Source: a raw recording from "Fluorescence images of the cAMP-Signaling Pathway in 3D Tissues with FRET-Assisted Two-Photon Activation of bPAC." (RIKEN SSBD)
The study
The light-activated adenylyl cyclase bPAC is fused to mTFP1, which absorbs two-photon light and passes the energy to bPAC by FRET (2pabPAC), so that cAMP production can be aimed at chosen cells. PKA activity is read with the FRET sensor Booster-PKA in MDCK cysts and mouse liver.

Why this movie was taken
It is one of several control recordings using the Y72L mutant (inferred to disable mTFP1), to compare with 2pabPAC and no-2pabPAC trials. Mouse hepatocytes, inferred in vivo, imaged at 1040 nm. Left: sensor brightness (grey). Right: smoothed acceptor/donor ratio over the baseline median, shaded by brightness, blue 0.85 through cyan, green and yellow to red 1.45 or more; higher means more PKA activity. Mean of 5 central planes 2 µm apart; 0.530 µm/pixel. Seventeen frames, about 30 s apart within runs: baseline 0-121 s; after local two-photon stimulation of 2 cells 210-330 s; after whole-field one-photon light (inferred mercury lamp) 397-518 s. One black frame marks each pause, when light was presumably given; exact times, doses and targets are unknown. No motion or bleaching correction, so the ratio may drift.

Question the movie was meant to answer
Does PKA activity in these mutant-expressing hepatocytes change after local two-photon or whole-field one-photon light, and if so, where?

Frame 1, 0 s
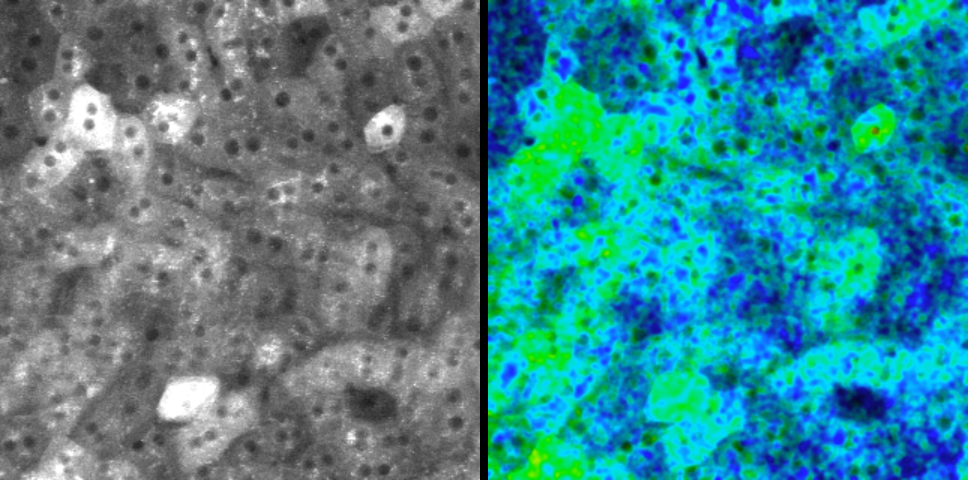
This is a sheet of liver hepatocytes, polygonal epithelial cells packed into plates, many of them binucleate, as shown by paired dark nuclei that largely exclude the Booster-PKA sensor. Its expression varies, with a few very bright cells among dimmer neighbours; the dark slits between plates are probably sinusoids.

In hepatocytes generally, glucagon or adrenergic receptors drive adenylyl cyclase, and the resulting cAMP frees PKA's catalytic subunits to promote glycogen breakdown and gluconeogenesis. Phosphodiesterases limit the signal, while gap junctions can pass cAMP between neighbours. bPAC bypasses the receptors by making cAMP directly under blue light. In the Y72L construct, mTFP1 presumably cannot harvest two-photon light for bPAC, but bPAC's own flavin should still absorb one-photon blue light. Local two-photon stimulation therefore tests whether mTFP1 is needed, and whole-field light tests whether the cyclase still works.

The tissue is now in its unstimulated baseline. Most cells sit near or slightly below the reference ratio, without a focus of strong PKA activity. Several bright cells read modestly higher, but this could reflect sensor expression or background as easily as greater PKA activity; the tiny peak at one bright cell's dim nucleus is probably ratio noise. One frame cannot show whether these differences are stable.

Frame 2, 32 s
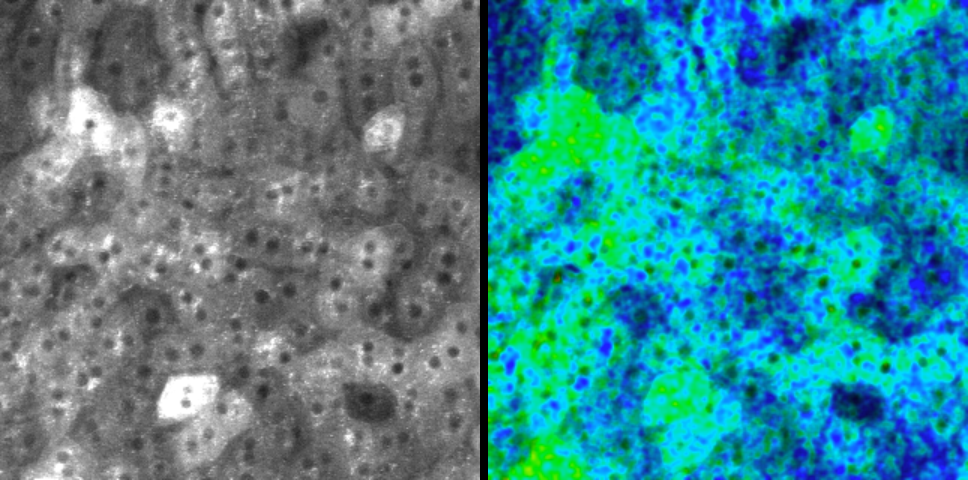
The hepatocytes hold their baseline PKA activity, with no cell or neighbourhood switching on over these 32 s. The strongly expressing group at upper left and the very bright cell low in the field still read modestly above their neighbours. These differences therefore persist for at least half a minute and are not frame-to-frame flicker. They could reflect steady differences in basal cAMP-PKA tone, but unequal sensor level or background would look just as stable.

The tissue itself has probably shifted in depth, as liver does in vivo with breathing and slow drift. Many nuclei have appeared or vanished within cells that stay put: the brightest lower cell now reveals two nuclei, while the bright cell at upper right no longer shows its dark one. That cell's tiny ratio peak has gone with it, and another speck has appeared in dim tissue at left, supporting the noise reading. Later small changes must be judged across whole cells, because each frame samples slightly different cytoplasm.

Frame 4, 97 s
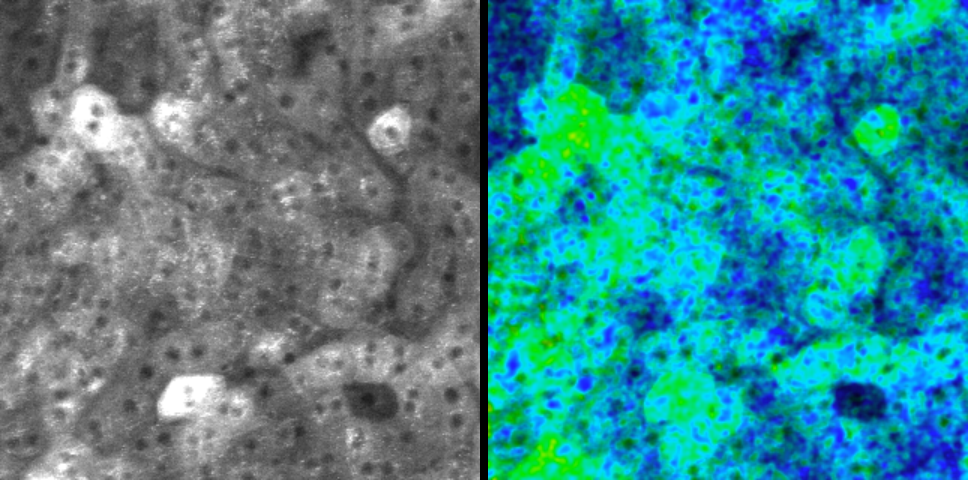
The hepatocytes stay at baseline PKA activity through 97 s. No cell climbs or falls steadily, and the modestly high upper-left group keeps its ratio while the plane through it changes.

The standing differences only partly follow sensor level. Brighter cells tend to read higher across the sheet, and the brightest lower cell sits about 0.04 above its much dimmer neighbour below. Yet the bright cell just right of the upper-left group reads low, so sensor abundance alone does not set the ratio. Real differences in basal cAMP-PKA tone remain possible, but uneven background could also contribute. Leaky bPAC is not needed to explain the unevenness, because liver without 2pabPAC in the same dataset has an even wider baseline spread.

The liver has moved again, mostly after 65 s. A second nucleus comes into view in the brightest upper-left cell, and narrow dark channels, probably sinusoids, now stand out between plates in the upper middle and at right. Because nuclei change at the same time, this is more likely a new optical section than vessels dilating.

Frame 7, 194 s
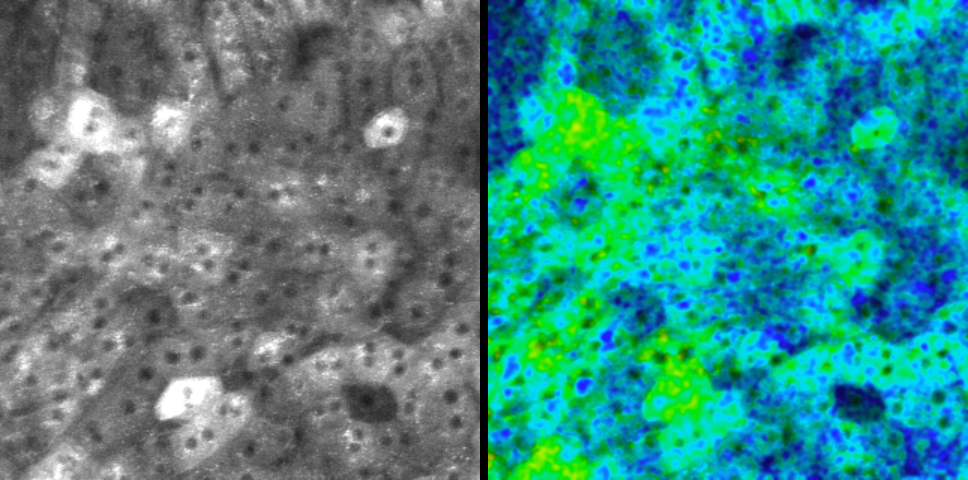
Two separate hepatocyte neighbourhoods have probably raised PKA activity in the first view after the local two-photon stimulation, matching the number of cells targeted. One focus centres on an ordinary binucleate hepatocyte just above the brightest lower cell and extends into that bright cell; the other is a patch of ordinary-brightness cells right of the upper-left group. They lie about 115 µm apart, each roughly 40 µm across, and their Booster-PKA ratios are up by about 0.12 and 0.10 from baseline. The rest of the sheet rises by only about 0.02, somewhat more in the upper-left group and the lower left, while the bright upper-right cell dips slightly.

Residual two-photon excitation, of bPAC's own flavin or through incompletely disabled mTFP1, could make a little cAMP in the targets, which may reach neighbours through gap junctions. The response is weak: the best focus exceeds its field by less than half as much as in a 2pabPAC recording from the same dataset. The target positions are unknown, so the match is circumstantial.

Tissue motion again changed nuclei and cell outlines across the pause, but similar motion during baseline produced no such focus. The shallow rise elsewhere could be ratio drift or a handling response.

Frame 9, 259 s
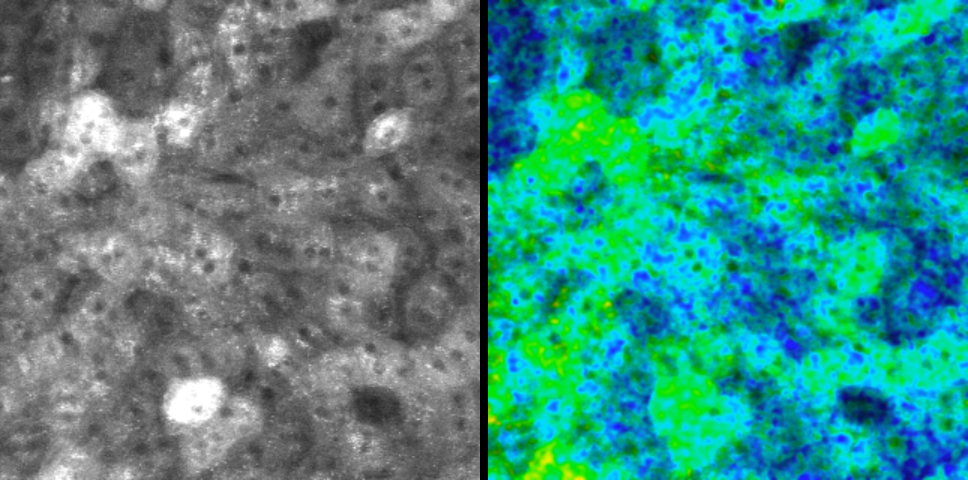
The two hepatocyte foci lose PKA activity by 259 s, as expected if a small pulse of cAMP is being cleared. The excess over surrounding tissue has halved or more: from about 0.09 to 0.04 around the cell above the brightest lower cell, and from about 0.06 to under 0.02 in the patch right of the upper-left group. Most of that fall came by 227 s. The foci do not grow outward, so any cAMP leaving them does not raise PKA over long distances, perhaps because phosphodiesterases limit its reach.

A different, shallow elevation persists. The sheet as a whole stays about 0.025 above baseline, and the upper-left group and lower-left tissue stay somewhat higher. Its breadth and steadiness look more like bleaching or a lasting ratio offset than a cAMP pulse, although sustained low PKA activity cannot be excluded.

The liver shifts again after 227 s, and nuclei fade or blur, including those of the brightest lower cell. The foci had already weakened before this, so lost focus does not explain their decline.

At right, a moderately high binucleate cell keeps the sharp border with its low neighbours that it had at baseline. That standing contrast may be basal PKA tone, sensor or background rather than a response.

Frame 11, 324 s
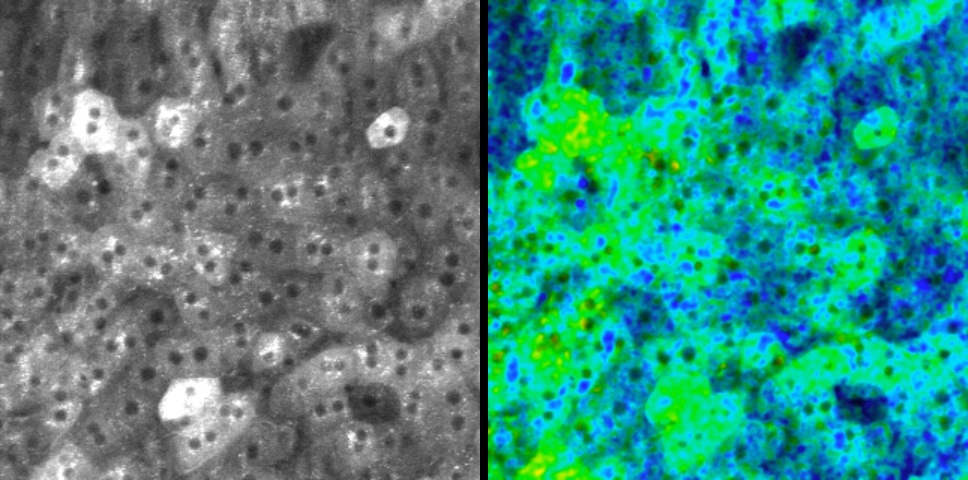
The two hepatocyte foci return almost to the level of surrounding tissue by 324 s, completing a weak local PKA pulse. The cell above the brightest lower cell and the patch right of the upper-left group now exceed their surroundings by less than 0.01, and the brightest lower cell is back to its usual small lead over its dimmer neighbour. Recovery over about two minutes suggests that phosphodiesterases and phosphatases have reversed a small dose of cAMP, and it argues against permanent bleaching as the cause of the foci.

The shallow elevation remains about 0.03 over the sheet, including the upper-left group, the lower-left tissue and the binucleate cell at right. A steady rise this broad is more likely an offset or slow drift. The cell beside the upper-left group rises at 291 s and partly falls back, so it shows no sustained activation.

Paired nuclei and cell borders are now sharp across almost the whole sheet, so much of their earlier fading was motion blur between the averaged planes.

Within several cells, granules near the nuclei coincide with low-ratio spots. These are probably autofluorescent lysosomes or lipofuscin rather than pockets of low PKA activity.

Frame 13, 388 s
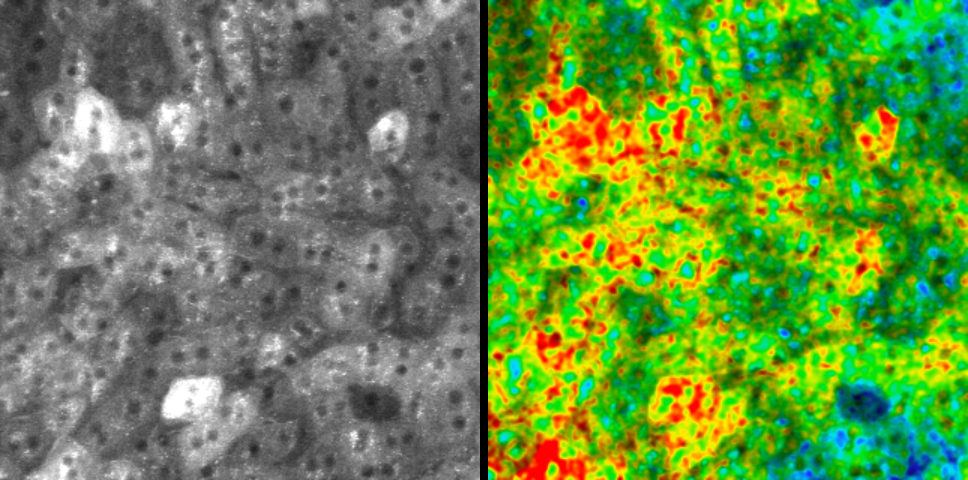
The hepatocytes have probably switched on PKA across most of the sheet after the whole-field one-photon light. Blue light excites bPAC's own flavin directly, so the cyclase can make cAMP even if mutant mTFP1 cannot pass it energy. The median Booster-PKA ratio jumps by about 0.20 across the pause. It ends highest in the upper-left group, the lower-left corner and the brightest lower cell, and also climbs in the isolated bright cell and the binucleate cell at right. Dim cells at the upper-left margin, which read low before, rise as much as any.

The response is uneven. The right-hand corners rise only about 0.07-0.08, including fairly bright cells at the top, so sensor brightness alone does not set it. Unequal bPAC expression or lamp exposure could explain this. Low-ratio granules persist within responding cells, fitting autofluorescence.

Tissue motion cannot readily explain a rise this broad. A lamp effect on the sensor contributes little: liver without 2pabPAC in the same dataset rises by only about 0.03 after its lamp exposure. The rise happened during the pause, so its speed is unknown.

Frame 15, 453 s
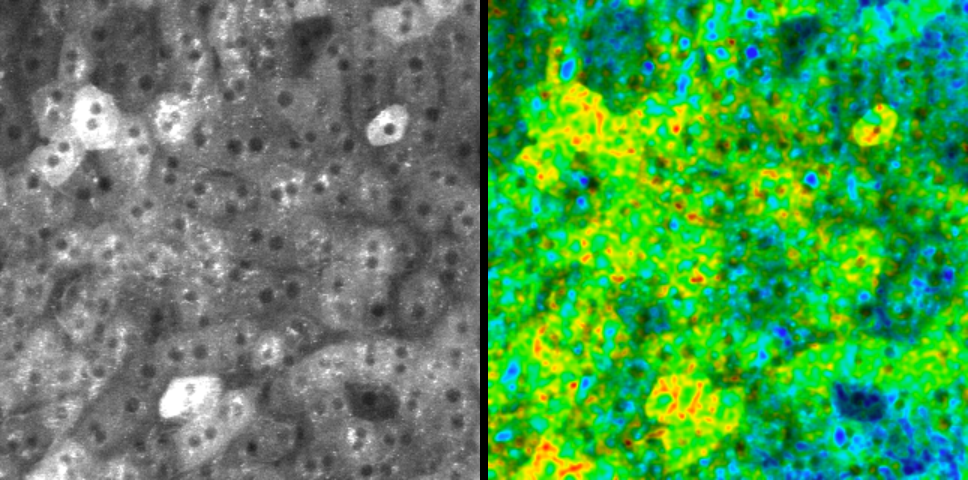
The hepatocytes are losing the PKA activity they gained after the whole-field light, probably because cAMP production has stopped. With the lamp presumably off, bPAC shuts down and phosphodiesterases clear cAMP; in neurons, bPAC-driven cAMP currents halve in about 10 s (PMC8522238). Phosphatases must then reset the Booster-PKA sensor, so the slower fall here need not track the cyclase itself. The ratio eases first in the lower-left corner and along the left side, while the brightest lower cell stays high to 421 s. By 453 s the decline is general, but about 60% of the lamp-induced rise remains and the strong responders still outrank their neighbours.

This reversal argues against donor bleaching, since permanent bleaching should not recover. The small lamp offset in liver lacking 2pabPAC barely decays. The right-hand corners peak at 388-421 s and then fall with the rest, so they probably made a weak response of their own, though shared drift could add to it. Paired nuclei sharpen in the upper-left group, so motion or depth changed too, making the exact decay rate in single cells uncertain.

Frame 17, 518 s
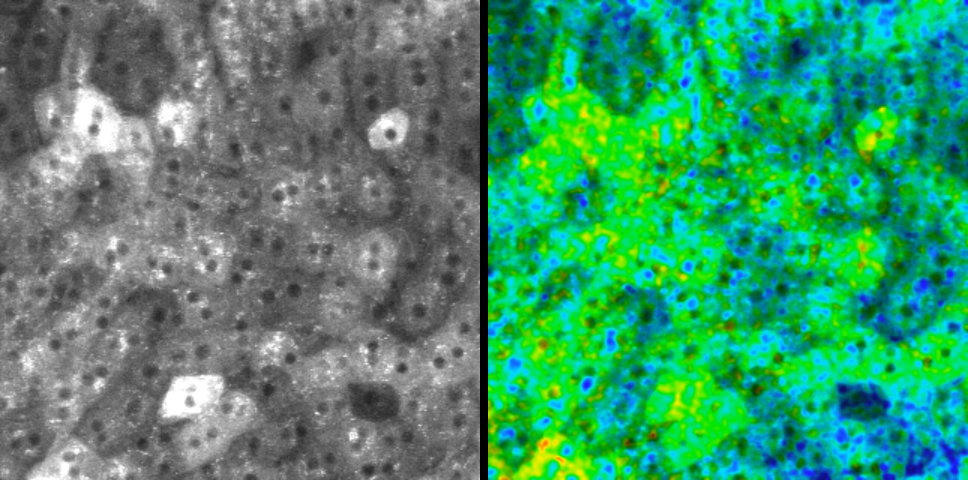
The hepatocytes have reversed about 70% of the lamp-induced PKA rise roughly two minutes after the first view, as expected if bPAC has gone dark and phosphodiesterases and phosphatases are outpacing any remaining synthesis. The median Booster-PKA ratio falls at each step to 518 s, passing half of its rise between 453 and 486 s. Recovery is incomplete: the upper-left group, the brightest lower cell with its dimmer neighbour, and the binucleate cell at right remain clearly above their starting ratios, and the lower-left corner stays highest.

Nuclei blur slightly at 486 s and sharpen again by 518 s while the ratio keeps falling, so motion does not drive the decline. Part of what remains may never decay, because the sheet already carried an offset of about 0.03 before the lamp and lamp light alone shifts the ratio by a similar amount in liver without 2pabPAC.

Overall, the mutant probably retains a cyclase that works under one-photon light. Local two-photon light left only the two weak foci, which had already faded, alongside a broad offset that did not decay like a cAMP pulse.

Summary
Hepatocytes use cAMP to switch on PKA and mobilise glucose, and phosphodiesterases and phosphatases switch it off. bPAC bypasses the hormone receptors by making cAMP in light. From 0 to about 130 s, the hepatocytes held a stable, uneven baseline. After local two-photon stimulation, two weak foci of raised Booster-PKA ratio appeared at 194 s, one in a cell just above the brightest lower cell and extending into it, the other right of the upper-left group. Both faded into a shallow, steady elevation of about 0.03 by 324 s. After whole-field one-photon light, the median ratio had jumped by about 0.20 at 388 s, probably through bPAC's own flavin. It then fell to 518 s, reversing about 70% of the rise, as cAMP synthesis probably stopped and the signal was cleared. Much of the left and centre was still above baseline, part of which may be lasting offset. Motion blurs the exact rates in single cells.

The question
The movie answers it largely. After local two-photon light, PKA activity probably rises weakly in two foci, as many as the targeted cells, by about 0.10-0.12 and for about a minute or two. The excess is less than half that seen in a 2pabPAC recording, and three other Y72L recordings show no focus, so this is at most a small residual response, and the unknown target positions leave it unproven. The surrounding shallow elevation behaves like an offset. After whole-field light, the ratio rises clearly and broadly, in the left, centre and several right-hand cells, but little in the right-hand corners. A no-2pabPAC recording rises by only about 0.03 and barely decays, so most of the response here needs the cyclase. Together this fits mutant mTFP1 relaying little or no two-photon energy to a working bPAC. Marking the targets and repeating the trial would settle the weak foci.

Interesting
1. The two foci after two-photon light appear in a mutant expected to be blind to it. Direct two-photon absorption by bPAC's flavin, a partly working mTFP1 or an unusually high dose could explain them. My confidence that they are real is fairly high, because baseline frames and the no-2pabPAC recording show nothing as large, but their cause is unknown. Varying power and wavelength at known targets, with a light-dead bPAC, would separate these.

2. Hepatocytes in the right-hand corners barely respond to the lamp, including fairly bright cells at the top. Other recordings with bPAC have poorly responding patches in different places, which favours patchy bPAC expression or cell state over a fixed lamp shadow. Staining bPAC and glutamine synthetase, and giving glucagon, would test expression, zonation and responsiveness.

3. Baseline ratio hardly predicts the lamp response. The upper-left group starts high and responds strongly, but dim cells at the upper-left margin start low and rise as much. Leaky dark bPAC can raise resting PKA in neurons (PMC8522238), yet baseline unevenness is at least as wide without 2pabPAC, so it is not needed here. PKA inhibition and a non-phosphorylatable sensor would show how much of the baseline pattern is PKA.

